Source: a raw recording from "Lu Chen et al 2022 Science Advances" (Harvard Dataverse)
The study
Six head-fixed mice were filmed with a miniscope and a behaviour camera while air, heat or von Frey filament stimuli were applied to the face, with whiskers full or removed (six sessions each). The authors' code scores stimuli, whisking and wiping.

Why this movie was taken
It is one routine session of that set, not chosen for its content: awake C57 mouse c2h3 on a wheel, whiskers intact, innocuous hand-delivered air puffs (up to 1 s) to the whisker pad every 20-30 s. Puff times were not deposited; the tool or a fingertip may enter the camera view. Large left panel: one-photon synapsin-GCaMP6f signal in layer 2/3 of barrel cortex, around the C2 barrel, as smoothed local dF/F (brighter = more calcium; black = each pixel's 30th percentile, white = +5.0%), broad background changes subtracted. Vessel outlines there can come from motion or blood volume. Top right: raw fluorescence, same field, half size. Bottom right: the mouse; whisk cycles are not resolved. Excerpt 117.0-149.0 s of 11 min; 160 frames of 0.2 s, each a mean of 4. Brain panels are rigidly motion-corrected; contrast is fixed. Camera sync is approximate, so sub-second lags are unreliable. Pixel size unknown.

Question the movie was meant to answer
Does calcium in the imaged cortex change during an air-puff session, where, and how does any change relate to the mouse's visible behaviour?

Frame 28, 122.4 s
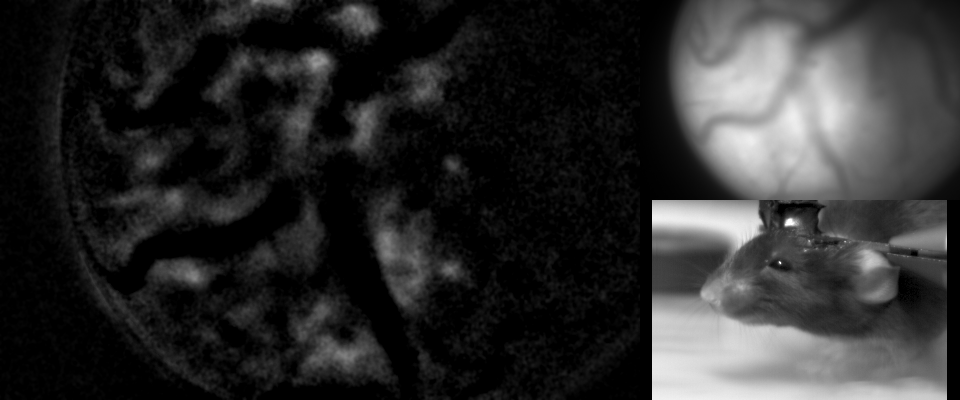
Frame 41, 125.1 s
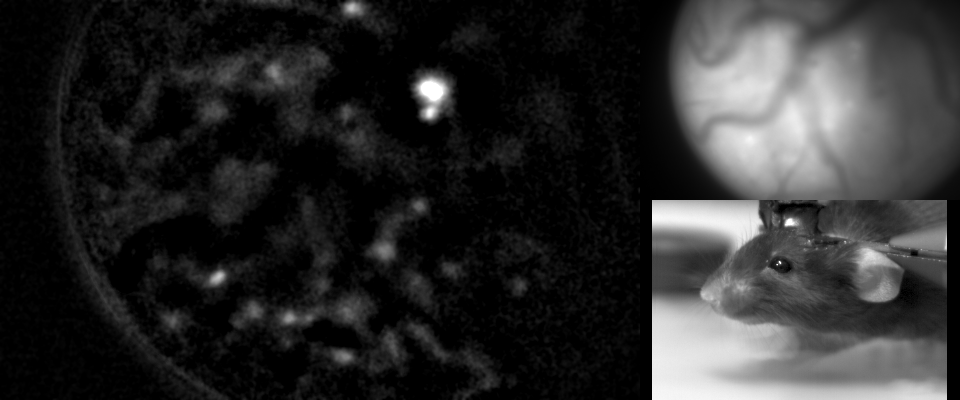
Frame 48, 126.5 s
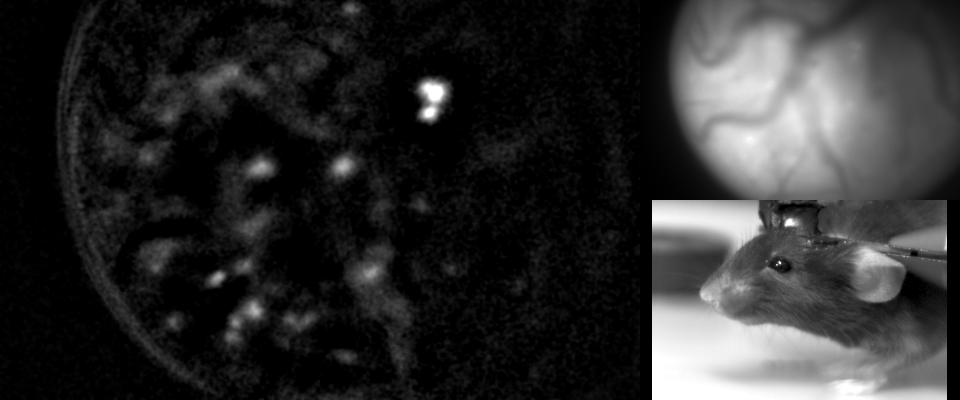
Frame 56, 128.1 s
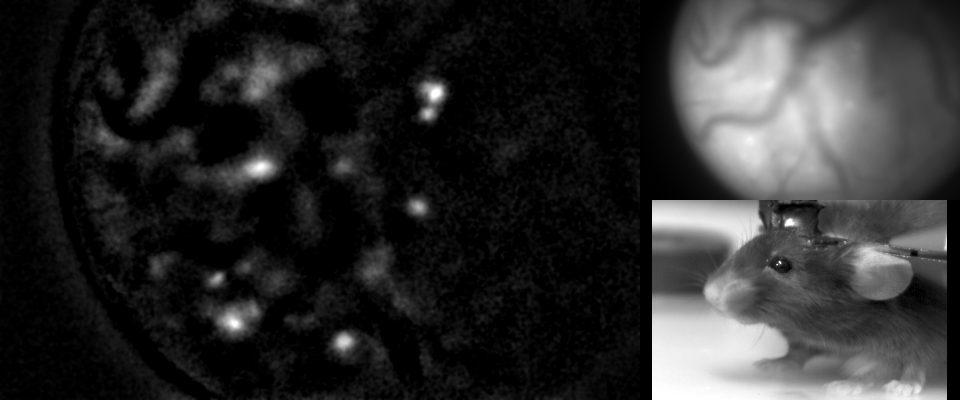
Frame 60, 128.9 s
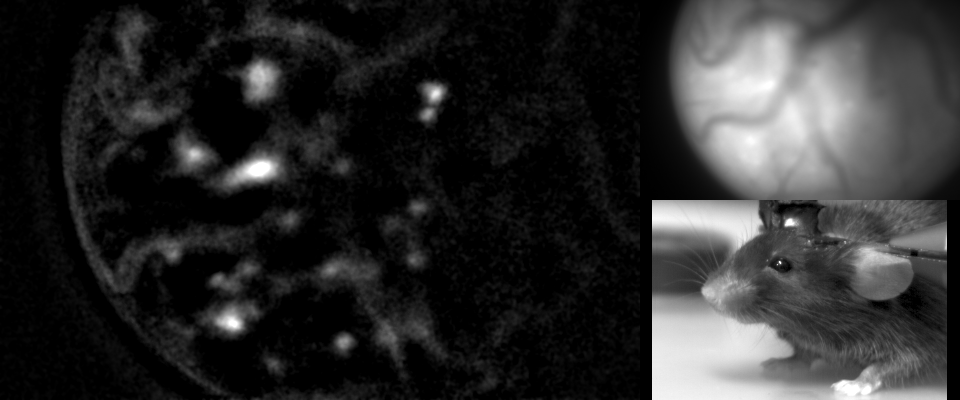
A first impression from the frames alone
The same small cortical sites become active 2-3 s after both startles. Seen: after the probable puffs at about 121.0 and 141.4 s, the strongest local patches form at the same two places (123.2 and 143.0-144.4 s). After the second startle the central-vessel site stays a compact spot as its surrounding glow fades. My notes put the pattern correlation away from vessels at 0.62 between startles, against 0.42-0.48 with the self-initiated run. Known: a direct whisker response in layer 2/3 starts within tens of milliseconds and GCaMP6f reports it well within a second. Inference: a peak at 2-3 s is too late for first-pass touch. It may mark a reproducible post-startle group driven by renewed running, whisking, arousal or re-afferent face input. The rival is a reproducible haemodynamic pattern, because both sites lie near vessels that darken at the same delay.

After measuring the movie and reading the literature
Two cortical spots brighten after both air puffs
In one mouse, two small spots in whisker cortex brightened after each of two air puffs, but they began to brighten within about a second, rose as nearby vessels darkened, and each also brightened without a puff (one weakly in a run, one as the tool returned), so they are not evidence of a special late startle response.

Untested first: there is no calcium-independent channel, no average over all puffs, and only one run onset, so neither cause nor startle-specificity can be proved here.

In one mouse, 2 of 2 named sites return within about 4 px after 2 of 2 clear puffs. In the unclipped raw panel they stand 4-5% above their vessel-free surround, against a resting sd of 0.06%, and residual motion explains at most 0.3%. They are not the only strong patches.

The startle reading is weaker. '2-3 s' is the time to peak. A and B start to climb 0.2-1.0 s after the eye is shut, though approximate sync makes that figure loose. A response that starts then cannot be called too late for touch; only its long growth needs more. Neither site is puff-specific: A rises 1.7% in the self-initiated run, and B reaches 4.8% at about 148 s, with the tool in view but the eye still open when the rise begins. The mouse started running at the first puff and was already running at the second; sustained L2/3 signals with running and touch are known (PMC6565743).

The growth also tracks blood vessels: darkening starts slightly earlier and peaks at frames 34 and 133, within 4 frames of A and B, with r about -0.8. GFP controls show that such occlusion can mimic calcium at locomotion onset. Yet B is silent in the run at a vessel change of -5.5% and high at the end at -6.5%, and A outlasts the vessel. I infer probable calcium at B and a mixture at A.

Specificity measurements disagree. For it: map correlation is 0.69 between puffs and about 0.5 with the run, and 0.63 vs about 0.42 far from vessels; 11 sites have their two largest events at the puffs, against 0-3 at shifted times. Against it: high-passed and far from vessels, puff-puff falls to 0.32, below the second puff's match with its own preceding frames, 0.37; top-peak matching gives 4 of 15, no better than some puff-free windows. Elsewhere, repeating sites exceed the shifted offsets in 3 of 5 movies (two of them with trimmed whiskers), but map correlation beats puff-free windows in only 1 of 5, marginally.

Background subtraction, one-photon projection and a 32 s excerpt with two puffs could exaggerate the likeness. The dependable conclusion is ordinary: puff- and movement-linked activity mixed with a reproducible vascular response. The source paper could not be read (searches 19, 24, 25, 30, 35).

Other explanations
(1) Purely haemodynamic or vessel-edge contrast, about 20%. FOR: r about -0.8 overall and -0.95 around puff 1; A abuts the vessel; a fit from frames 1-60 predicts B at puff 2 exactly (residual 0.0); puff-top sites have median r -0.88 with the vessel vs -0.05 for others (partly circular, as both are puff-locked). AGAINST: B separates from the vessel in the run and at 148 s; A outlasts it; puff-top sites are not nearer vessels (median 7.6 vs 8.0 px).
(2) A dedicated late post-startle group, about 6%. FOR: 11 sites vs 0-3 at shifted offsets, 4 vs 0-2 of them more than 8 px from vessels; unfiltered map correlation higher between puffs than with the run. AGAINST: A rises in the run; B rises at about 148 s with no visible startle and is not among the ten puff-top sites listed; early onset; top-15 peak match 4 of 15, no more than some puff-free windows; mixed repeats.
(3) Pure first-pass touch, about 5%. FOR: early onset. AGAINST: growth for about 1-2 s after the tool leaves view; repeating sites also with trimmed whiskers.
(4) Residual motion, about 1%: at most 0.28% vs 4-5%.

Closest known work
NEAREST: PMC6565743 (opened), two-photon imaging of barrel cortex in running mice: 32% of L2/3 neurons rise at running onset, the rise lasts seconds, and L2/3 touch responses are sustained. Same: slow L2/3 signals with running and touch. Differs: wall touch rather than air puff; resolved cells. Left as new: only that two spots recur over two puffs in one mouse.
PMC12119086 (opened): GFP changes of about 1% at locomotion onset in L2/3, correlated with vessel dilation and spatially heterogeneous. Same: the rival. Differs: V1/ACC; our spots stand 4-5% above local surround.
PMC7556878 (opened): locomotion drives dilation and neuronal calcium together in somatosensory cortex.
PMC9010417 (opened): locomotion timing changes whisker-evoked haemodynamics in awake mice.
PMC9250522 (opened; my search terms returned no relevant passage). PMC11931294 (not opened; abstract).

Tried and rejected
Clipping at the 30th percentile as the whole cause: rejected with the unclipped raw panel. Residual motion: rejected by simulated shifts. Linear vessel model from frames 1-60 as the full account: fits B at puff 2 (0.0), fails in the run (-1.9) and at the end (+1.6). Vessel distance as a discriminator: uninformative. PROCESSING: 0.2 s averaging hides any fast touch response; the background subtraction can brighten tissue beside a darkening vessel, and my local subtraction is not free of this although vessel pixels were excluded; one-photon projection cannot separate cells from neuropil or overlying vessels; the 32 s excerpt holds two clear puffs. The shifted-offset null has only nine offsets, and its later ones overlap the puff tail. First alignment was offset, redone; checks gave no output, redone in a check.

